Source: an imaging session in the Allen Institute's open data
# VIP cells settle at a level that depends on the picture, in a mouse that largely ignores its task

The mouse in this session had almost stopped playing its game. It ran for about three quarters of the hour and reported only 25 of 335 picture changes. The VIP interneurons of its visual cortex followed the screen regardless. They marked the changes that the mouse let pass, and they climbed when a flash was left out.

They also did something that VIP cells are not known for in this task. Once a picture had been repeated a few times, their average activity settled at a level that depended on which picture it was. That level differed twofold between pictures and lasted through the blank gaps between flashes. Overall the flashing pictures seemed to restrain these cells, which were most active, on average, when the screen was left grey.

## The circuit and the experiment

VIP cells are inhibitory neurons named for the vasoactive intestinal peptide that they make. Other work has shown that they mainly inhibit somatostatin interneurons, which inhibit pyramidal cells. Active VIP cells can therefore free pyramidal cells from inhibition. Somatostatin cells inhibit VIP cells in return, and the two have opposite tastes: weak stimuli favour VIP cells, and high contrast suppresses them (Millman et al., 2020, eLife). Running also excites VIP cells.

Here 56 VIP cells were imaged with the calcium indicator GCaMP6f, about 11 times a second, in a seven-month-old male mouse. Eighteen lay in primary visual cortex (V1), at depths of 150 and 225 µm. Thirty-eight lay in the neighbouring lateromedial area (LM), at 75, 150, 225 and 300 µm. Activity is given as per cent fluorescence above a cell's quiet baseline, and differences as percentage points.

One of eight natural pictures flashed for 0.25 s every 0.75 s, with grey in between. After a variable number of repeats the picture changed, and a lick then earned water. On 189 occasions a flash was omitted. Five minutes of grey screen came before and after the task, and a short film, shown ten times, ended the session. The mouse caught 17 of 49 changes in the first ten minutes and none of the 146 in about the last 25 minutes.

The pictures were neither new nor overtrained: the mouse had met this set in three earlier sessions. That stage matters, because VIP cells are driven by novel pictures, whereas they are suppressed by familiar ones and ramp up between them (Garrett et al., 2020, eLife). Measurements without a citation come from this one session. The mechanisms offered are interpretations, since no other cell type was recorded.

## Each picture sets a level

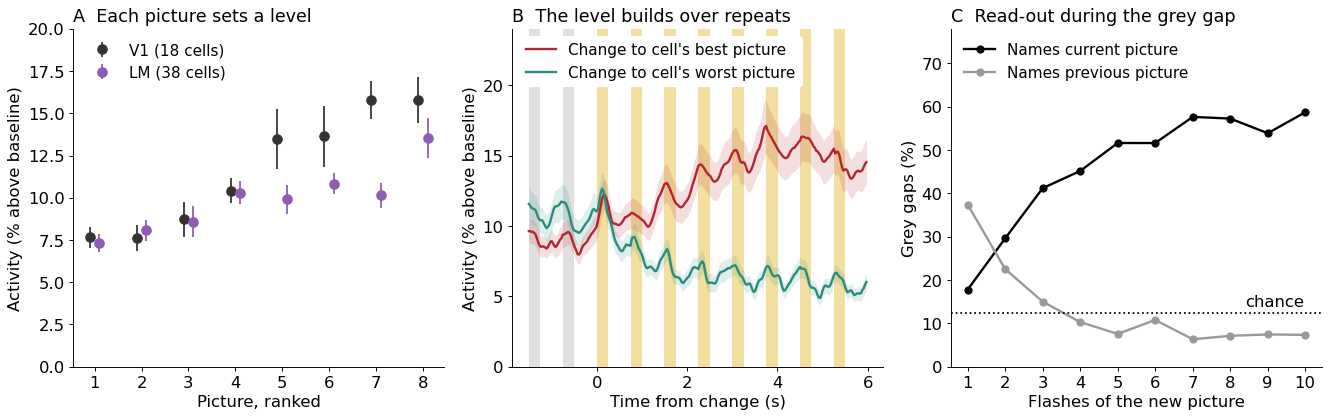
Once a picture had been shown five times or more, activity depended on which picture it was in 46 of the 56 cells. V1 cells averaged 7.6% under the least effective picture and 15.8% under the most effective. LM cells ranged from 7.3% to 13.5% (panel A). The two areas largely agreed about the pictures, with a correlation of 0.84, and so did the first and second halves of the hour, at 0.80. One picture was the favourite of 19 of the 46 cells. Yet the cells were not copies of each other, and the preferences of two cells correlated by only 0.27 on average.

These preferences held on trials that played no part in choosing them. Cells averaged 15.8% under their best picture and 6.7% under their worst, and 51 of 56 kept that order. The signal outlasted the flash. Activity in the second half of a single grey gap identified the current picture 55% of the time on held-out trials. Chance is 12.5%, and the best of 100 shuffles reached 16%.

The mouse's behaviour did not carry this information. Running, pupil size, eye position and brain motion together identified the picture only 16% of the time, and removing their influence left the cells at 55%. Removing more of the surrounding tissue's fluorescence left them at 53%. State did affect how clear the signal was: accuracy was 62% during running and 35% at rest. Identity was also a modest part of the whole, explaining about 9% of a typical cell's variation from one run of repeats to the next, against 2% by chance.

Some of the signal in the gap must be calcium left over from the flash, but probably not all. In cells that climb during the gap, the climb was 4.1 points after the best picture and 2.4 after the worst. Decaying calcium alone would give the opposite order. This evidence is modest, as only 14 of 23 such cells showed the difference.

A likely mechanism is that each picture recruits its own mixture of local excitation and somatostatin inhibition. The ranking shared across cells could reflect something as simple as how much contrast each picture puts on this patch of the visual field. The pictures were not available to test that.

## The level takes several flashes to change

After a change to a cell's best picture, its activity averaged 10.7% over the first flash and gap, 12.4% over the third and 15.9% over the sixth. After a change to its worst picture, activity slid from 10.0% to 6.9% by the third flash and then stayed near 6% (panel B, where yellow marks the new picture). The full difference took three to four seconds to develop.

The population's signal therefore lagged behind the screen. In the first gap after a change it pointed to the previous picture 37% of the time and to the new one only 18%. The new picture took the lead in the second gap and passed 50% in the fifth (panel C).

VIP cells are known to gain strength during sustained stimulation, while most somatostatin cells weaken (Heintz et al., 2022, Nature Communications). Fading inhibition would produce such a build-up. However, calcium also accumulates. About a third of the extra signal from an omission remained one flash cycle after its peak, and about a sixth after two. The lag is established for the cells' calcium, and their firing may switch considerably faster.

## Two kinds of cell take turns, at different depths

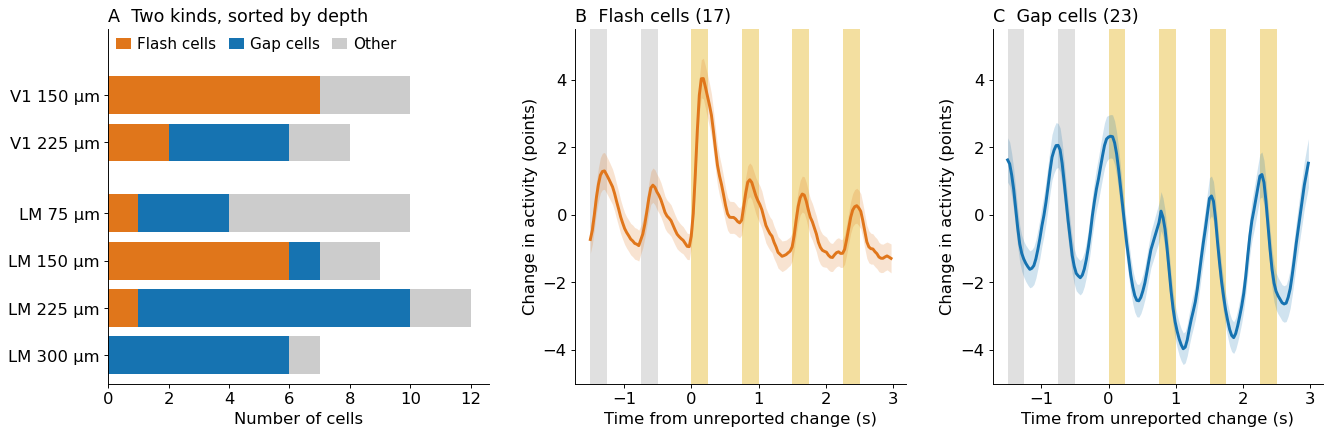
On top of these slow levels, cells rose and fell with every flash, in two opposite ways. Seventeen "flash cells" rose while the picture was on, by 1.7 points on average. Twenty-three "gap cells" climbed by 3.0 points through the grey interval and dropped by 2.5 points when the picture returned. The other 16 did both or neither, so the two kinds may be the ends of a continuum. In all, 28 cells, half of the sample, fell significantly during the flash. The division was stable: 38 of the 40 flash and gap cells leaned the same way in both halves of the hour.

The two kinds lay at different depths (panel A). At 150 µm there were 13 flash cells and one gap cell. At 225 and 300 µm there were three flash cells and 19 gap cells. V1 and LM each showed the shift on their own, LM more convincingly. It was not a smooth gradient, since the ten LM cells at 75 µm included three gap cells and one flash cell.

Flash cells resemble the published response to novel pictures, and gap cells the response to familiar ones. On the fourth encounter with these pictures, both modes were running at once, only 75 µm apart. One guess is that deeper VIP cells adopt the familiar mode first. Another is that they are a distinct subtype, more strongly inhibited by any picture. A single day cannot separate these ideas, and each depth in each area is represented by just one field of view.

## Unreported changes push the two kinds in opposite directions

Most changes drew no lick at all, which exposes the circuit's response without reward or drinking. On such changes, about 20 of the 56 cells had a larger early response than they did to a repeat. These included most of the flash cells but only four of the 23 gap cells.

Flash cells rose by 4.3 points to the first flash of a new picture, against 1.5 points for a well-repeated one (panel B). The response peaked within about 0.2 s, and the enhancement was gone by the second flash. It was still 4.0 points in the last quarter of the hour, when the mouse reported nothing. Rewarded changes gave a larger response, 6.9 points, but they came mostly early in the session and during faster running.

Gap cells were instead held down (panel C). Their first climb after a change shrank from 3.1 to 1.8 points. During the second flash cycle they sat 2.1 points below their earlier level of 13%, and they recovered over the next few flashes. Twenty of the 23 moved in this direction, and ten did so significantly, all of them in LM.

The mouse barely slowed on these trials, by 0.4 cm/s from 18 cm/s, and the dip was still 2.0 points after allowing for speed and pupil size. Among the 64 changes with the steadiest speed the median dip was also about 2 points, although a few large bursts made the average smaller and unreliable.

Adaptation could explain both effects. A new picture reaches pyramidal cells that have not been tired by repetition. Their stronger volley would excite flash cells directly and recruit extra inhibition onto gap cells. On this view the mouse's failures to respond were not failures of the change to reach visual cortex.

## The omission ramp looks like the start of a release

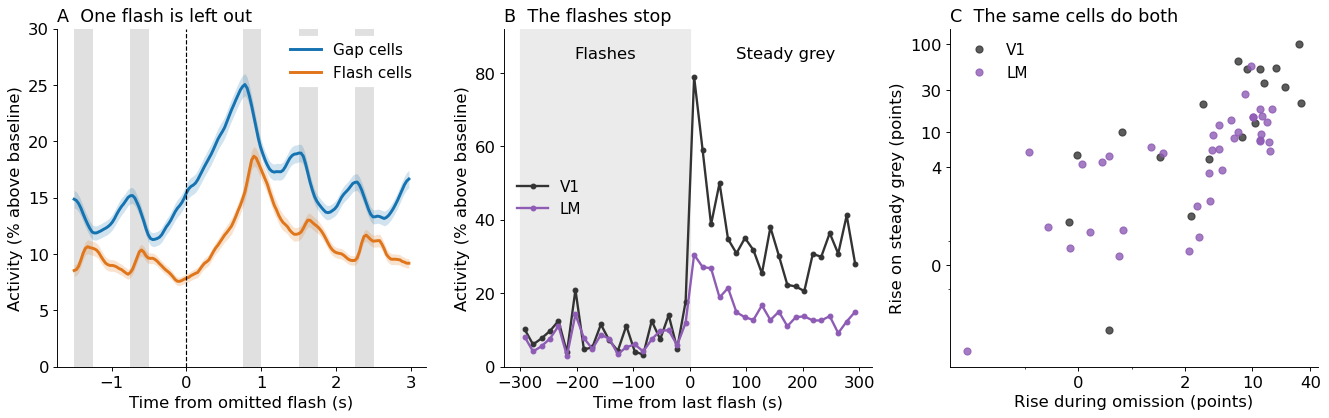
When a flash was omitted, 42 of the 56 cells rose and none fell significantly. Mean activity doubled, from 10% to 20%, and turned down only when the next picture arrived. Gap cells simply continued the climb that they had already begun, with no obvious kink when the flash was due (panel A). Seven flash cells joined in. As a group, flash cells were halfway up their ramp later than gap cells, at about 0.5 s against 0.35 s.

The ramp itself is a standard result. Here it did not need the mouse's engagement. It measured between 6.7 and 7.9 points in each quarter of the hour, while performance fell to zero. It did not depend on how recently a change or another omission had occurred. It grew somewhat with running speed, but was still 5.1 points in the 11 omissions during rest.

The end of the task was in effect an omission that lasted five minutes (panel B). V1 cells went from 8.7% in the last five minutes of flashes, a rather quiet stretch, to 35.7% on grey. LM cells went from 7.3% to 16.2%. In all, 54 of 56 cells rose, and 27 were more active than in any five-minute stretch of the task. The rise began with a running bout 3 s before the last flash and was highest in the first half minute. In the last minute activity was still about two and a half times its late-task level.

Running does not explain this. Grey beat flashes both while the mouse ran (25% against 10%) and while it rested (16% against 4%). Arousal may explain part, as the pupil was wider on grey. At matched speed and pupil size, grey beat the last ten minutes of flashes clearly in V1 (36% against 15%) but only narrowly in LM (16.5% against 13.8%). The grey period before the task also exceeded the first five minutes of flashes, though by less (17% against 11%, with 37 cells higher), and the pupil was no wider then.

The cells with the largest omission ramps were those that gained most on the final grey (panel C, on compressed scales). The rank correlation was 0.76, or 0.64 after allowing for how active each cell was in general. For the grey before the task it was only 0.37. The simplest reading is that each flash inhibits these cells, and that an omission shows the first second of their recovery. This needs no prediction of the missing picture. Electrical recordings in the same task have likewise found cortical firing that ramps straight through the omission (Nitzan and Buzsáki, 2025, Science Advances). Expectation could still add to the ramp, because flash timing was never varied here.

Earlier work found that VIP cells carry no information about the preceding picture during omissions (as summarised by Najafi et al., 2025, iScience). This session partly agrees. The extra rise during an omission did not detectably depend on the picture in any cell, and it identified the picture only 17% of the time, within the range of shuffles. But the level on which the rise rode still identified the picture 34% of the time, more than a second after it was last seen. That level had hardly faded: best and worst pictures were 9.4 points apart before the omission and 8.2 at its end. A general ramp seems to sit on a picture-specific pedestal.

## Activity fell when the mouse stopped to drink

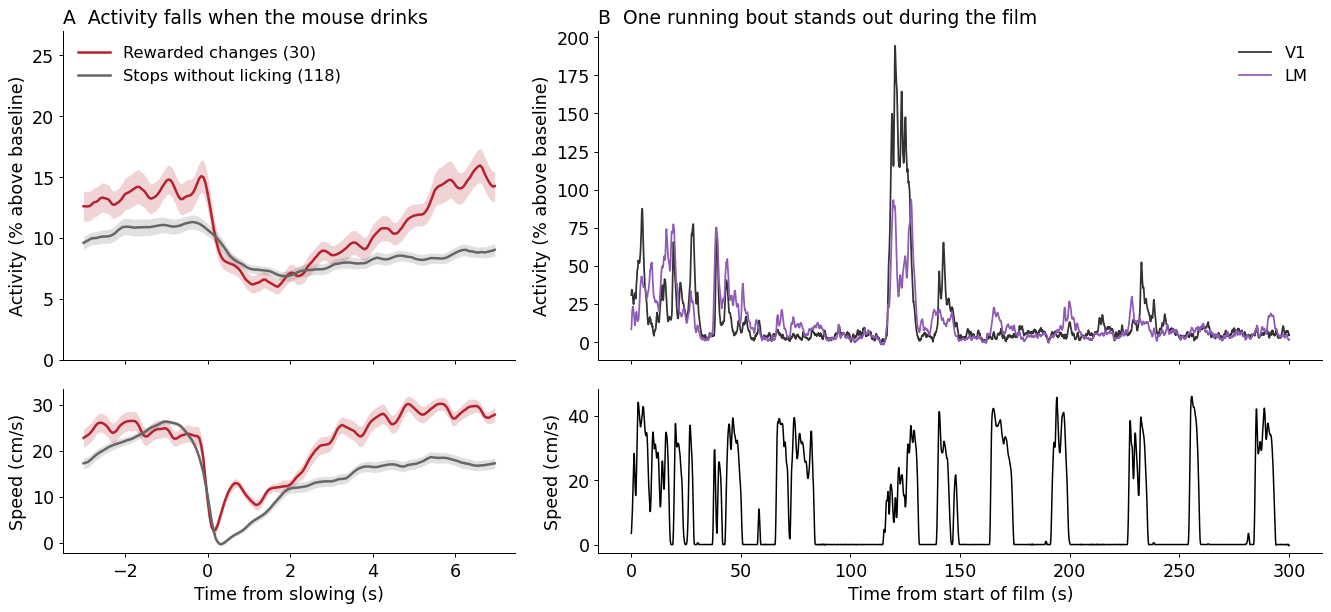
Activity increased with running speed in 41 cells and decreased in one. During the task the population averaged 11.9% while the mouse ran and 4.4% while it rested. From moment to moment the link was loose, with a median correlation of 0.14.

Reward activates VIP cells across the cortex in mice learning an auditory task (Szadai et al., 2022, eLife). That was not seen here. After the 30 rewarded changes, five of which brought free water, mean activity halved from 13.8% to 6.7% (panel A). Twenty-five cells fell significantly and none rose. At most two rose even in the first second after the water.

The mouse braked to drink, and stops without any licking brought activity down to nearly the same floor, 7.2%. The fall is therefore probably the loss of the drive that accompanies running. A small reward signal could be hidden beneath it, and water may have meant little to this animal.

## Quiet cells joined one great burst

Seven cells barely followed the flashes. Their average responses to flashes, gaps, changes and omissions were all below 1.5 points. Four of them lay at 75 µm in LM.

Five of these seven reached 42% to 103% during a single event in the film. The mouse had stood still for 32 s and then began to move slowly. For about ten seconds the whole population averaged 81%, and 21 cells reached their highest activity of the session, its first minute aside (panel B). Both areas took part, and the brain was no more displaced than in an ordinary bout. The same film frames evoked far less on the other nine showings, though the mouse was mostly still for eight of them.

Neither speed nor pupil size accounts for the burst. In its first eight seconds the mouse averaged 14 cm/s and the cells 64%. Six later bouts were faster, at 21 to 37 cm/s, and widened the pupil about as much, yet gave only 8% to 21%. A surge of a neuromodulator such as acetylcholine on rousing is one guess, and one event cannot test it.

What set the burst apart was that so many cells were active together for so long. Over any ten seconds of the task, or of the film's lively first minute, the population reached at most 44%. Single cells went as high at other times: 29 had a higher one-second peak during the task than in the burst. Even the seven quiet cells had task peaks of 32% to 120%, so they could be strongly active without following the flashes.

## What this suggests about the circuit

In this mouse, VIP activity behaved like a balance between a drive linked to the animal's state and a restraint imposed by the pictures. The identity of the picture helped to set where the balance came to rest. A change briefly excited the flash cells and held down the deeper gap cells, and a blank screen let most of the population rise, especially in V1. All of this went on with little or no task performance. If these cells disinhibit their neighbours as VIP cells do elsewhere, then the amount of disinhibition in upper visual cortex depends on what the animal has been looking at, as well as on how aroused it is.

